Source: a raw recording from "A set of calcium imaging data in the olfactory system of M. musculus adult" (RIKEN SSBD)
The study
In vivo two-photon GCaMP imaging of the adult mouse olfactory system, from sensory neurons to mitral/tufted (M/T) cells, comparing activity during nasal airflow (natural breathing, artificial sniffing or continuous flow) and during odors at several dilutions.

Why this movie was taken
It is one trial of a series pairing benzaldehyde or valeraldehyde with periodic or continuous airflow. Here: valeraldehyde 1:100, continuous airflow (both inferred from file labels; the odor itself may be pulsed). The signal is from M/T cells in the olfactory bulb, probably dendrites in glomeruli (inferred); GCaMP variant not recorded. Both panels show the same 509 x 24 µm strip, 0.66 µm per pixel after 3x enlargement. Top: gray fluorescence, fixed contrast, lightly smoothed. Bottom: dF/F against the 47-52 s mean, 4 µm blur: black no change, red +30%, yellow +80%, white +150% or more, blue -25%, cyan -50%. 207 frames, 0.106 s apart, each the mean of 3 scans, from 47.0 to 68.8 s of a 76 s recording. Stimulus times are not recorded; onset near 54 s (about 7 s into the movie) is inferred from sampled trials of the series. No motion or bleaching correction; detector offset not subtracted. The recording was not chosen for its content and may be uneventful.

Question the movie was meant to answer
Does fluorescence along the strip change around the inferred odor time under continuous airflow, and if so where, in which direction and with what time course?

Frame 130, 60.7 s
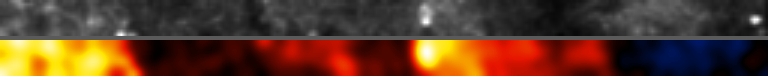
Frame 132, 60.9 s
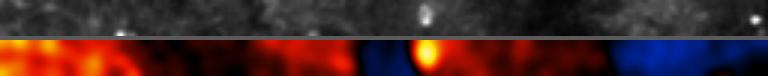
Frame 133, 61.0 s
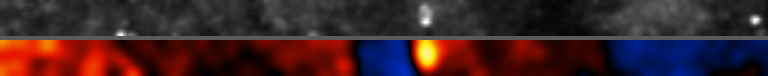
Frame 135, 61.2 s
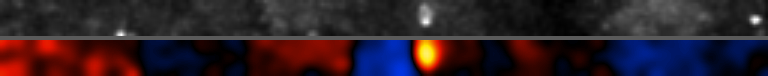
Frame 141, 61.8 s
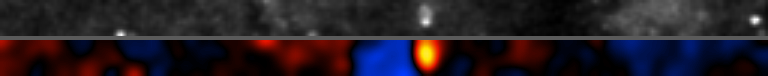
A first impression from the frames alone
Seconds-long, sharply bordered undershoot after the last burst. The middle unit passes through baseline within about 0.3 s of the trough, reaches about 15-20% below by about 62 s and recovers by about 66.5 s. Its edges match the unit that led the odor bursts, and neighbours on both sides are still positive at 61.0 s. Indicator decay should end at baseline, and bleaching should not recover. Lost tonic airflow drive, post-excitatory hyperpolarization, sensory axon depression or lasting GABA are inferred candidates. It resembles a negative afterimage confined to one odor channel.

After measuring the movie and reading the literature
One smell unit goes quiet after odor
After a strong smell (valeraldehyde) ends, one sharply bordered patch in a mouse's smell center falls below its resting level and recovers within about five seconds, in three of three recordings of the same strip; under steady airflow (two of two) no other patch shows a recovering dip.

First, what counts against the reading: the direct tests of mechanism (airflow without odor, sensory-terminal imaging, inhibition block) cannot be run here, and one runnable test went against the idea of a mark left on one odor channel. In the only periodic-airflow valeraldehyde trial (110), the response to each artificial sniff fell after odor in 6 of 6 units, not just in the middle one.

What is seen is solid. In the main movie the middle unit falls from its last odor burst through baseline, reaches -22% on the colour panel at 62.6 s (baseline SD 3%) and recovers with a midpoint near 64.7 s. A scan of 48 equal blocks, without choosing the unit, finds recovering dips in the same four blocks in 3 of 3 valeraldehyde movies. Under continuous airflow, 2 of 2, no other block passes; in 110 the far-right, airflow-sensitive unit passes as well and 27 of 48 blocks sag. Beads stay put and hold their brightness, the far-right pattern keeps r = 0.99, and baselines agree between trials. The unit's own texture correlation falls during the dip and returns, so local focus change is excluded only indirectly. Averaging of three scans, blur and the excerpt cannot make this recur in one place.

In benzaldehyde the unit behaves differently: 3 of 3 movies show excitation for about 0.5-1.3 s, then suppression that begins during odor and has not recovered at the end of the clip (0 of 3 recover). In the one periodic trial (106) its sniff response is abolished, 0.00-0.03 of the pre-odor value, with the other five units keeping at least 0.23. Excitation was smaller than with valeraldehyde, so suppression does not simply scale with prior activity.

The best reading, inferred, is temporary loss of ongoing, partly airflow-driven activity in one glomerulus. The unit has such activity to lose, and its lowest levels are similar in both airflow modes (69-79 units from baselines of 114-193). The cause is untested. Adaptation or block of its sensory neurons (35%) and lasting inhibition (30%) are nearly equal; common airflow reduction (12%) explains 110's shared loss but not the selective dip in 109 and 108, and at benzaldehyde offset the far-right unit and L2 rise in 6 of 6 unit-trials.

The nearest opened paper, PMC13066794, already describes suppression of odor-driven M/T glomeruli after odor offset in mice and calls the pattern an inverted afterimage. What remains new is a detail: one unit in one strip, at one dilution, compared across two odors and two airflow modes. The presumed source paper was not readable and may plot it. Imaging sensory axon terminals in this glomerulus under the same protocol would separate the two leading causes.

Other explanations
Mechanism shares sum with the 35% above to about 100%.
1) Lasting intra- or interglomerular inhibition (about 30%). For: reduced sniff responses in 6 of 6 units of 110, including weakly excited ones; benzaldehyde silence coincides with prolonged activity of neighbours. A border structure decays (tau 2.8-3.0 s) as the unit recovers, r = -0.89, -0.94, -0.98. Against: other units correlate at up to -0.84, any two monotonic curves do, and the cell type is unknown. In benzaldehyde the same structure decays while the unit does not recover.
2) M/T intrinsic hyperpolarization (about 12%). For: follows excitation, unit-wide. Against: depth does not follow excitation area; similarly driven neighbours show no deep recovering dip under continuous flow.
3) Common reduction of airflow at odor offset (about 12%, raised from my first version). For: sniff amplitude falls in 6 of 6 units of 110; the far-right and other baselines sag. Against: in 109/108 only the middle unit recovers; at offset in 104, 105 and 106 the far-right unit and L2 rise, in 6 of 6 unit-trials. It cannot by itself explain the middle unit's selective dip.
4) Receptor-level inhibition by lingering odor (about 8%): plausible for benzaldehyde, untested.
5) Motion, focus, bleaching or display artefact (about 3%). For: the unit's texture correlation falls. Against: immobile beads, recovery, same 4 blocks in 3 of 3 movies.

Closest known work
Nearest: PMC13066794 (opened, matching passages; 2026): M/T glomerular dendrites in Thy1-GCaMP6f mice show post-odor OFF patterns anticorrelated with ON patterns, partly from suppression of ON-responding glomeruli, called inverted odor afterimages; mechanism left open. Same: ON-responding glomeruli suppressed after odor offset. Differs: awake, 5 s odor, population analysis; controlled airflow was not found in the passages read. Left as new: only the detail of one unit followed under continuous versus periodic airflow.
PMC8059884 (opened): MT suppression mostly accompanied by glutamate reduction; concerns mechanism.
PMC4585128 (opened): 30 s odor reduces later glomerular odor responses for minutes, attributed to sensory-neuron adaptation. Differs: odor probes, minutes.
PMC13116878 (opened): resting glomerular activity is uneven and depends on sensory spiking and airflow. Same premise; no post-odor dip found in the passages read.
PMC3578271 (opened): OFF and INHIBITED juxtaglomerular neurons; different cells.
PMC4672005 (opened): adaptation of M/T responses to odor; it cites 'odor afterimage' (PMC3761593), which was not open.
PMC8275716 and PMC5719977 (opened): nothing matching found.

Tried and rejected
Unit-specific loss of the sniff response after valeraldehyde: rejected, 6 of 6 units are reduced in 110. Strict confinement to one unit: rejected for 110, kept for recovering dips in 109 and 108. Undershoot deeper after more excitation: rejected. Elevated baseline, bleaching, lateral motion: rejected. Border structure as inhibitory neuron: not supported; its centroid also moves by 4.5 x -5.4 displayed px in the dip because an adjacent structure lights up. Absolute calibration of the gray panel: failed, implied offsets 88-146 units, so its percentages are used only for comparison. Earlier statements that the left and right neighbours are weakly sniff-modulated stand, but the idea that they simply hide a dip is unproven.
Processing: each frame averages 3 scans, the gray panel is lightly smoothed, the colour panel has a 4 um blur; none makes a dip about 45 um wide and 4 s long recur in the same blocks. The 0.6 s sniff has about 5.7 frames per cycle, so aliasing is unlikely. One plane, no projection. The excerpt stops at 68.8 of 76 s, so lasting benzaldehyde suppression is only known to the clip end.

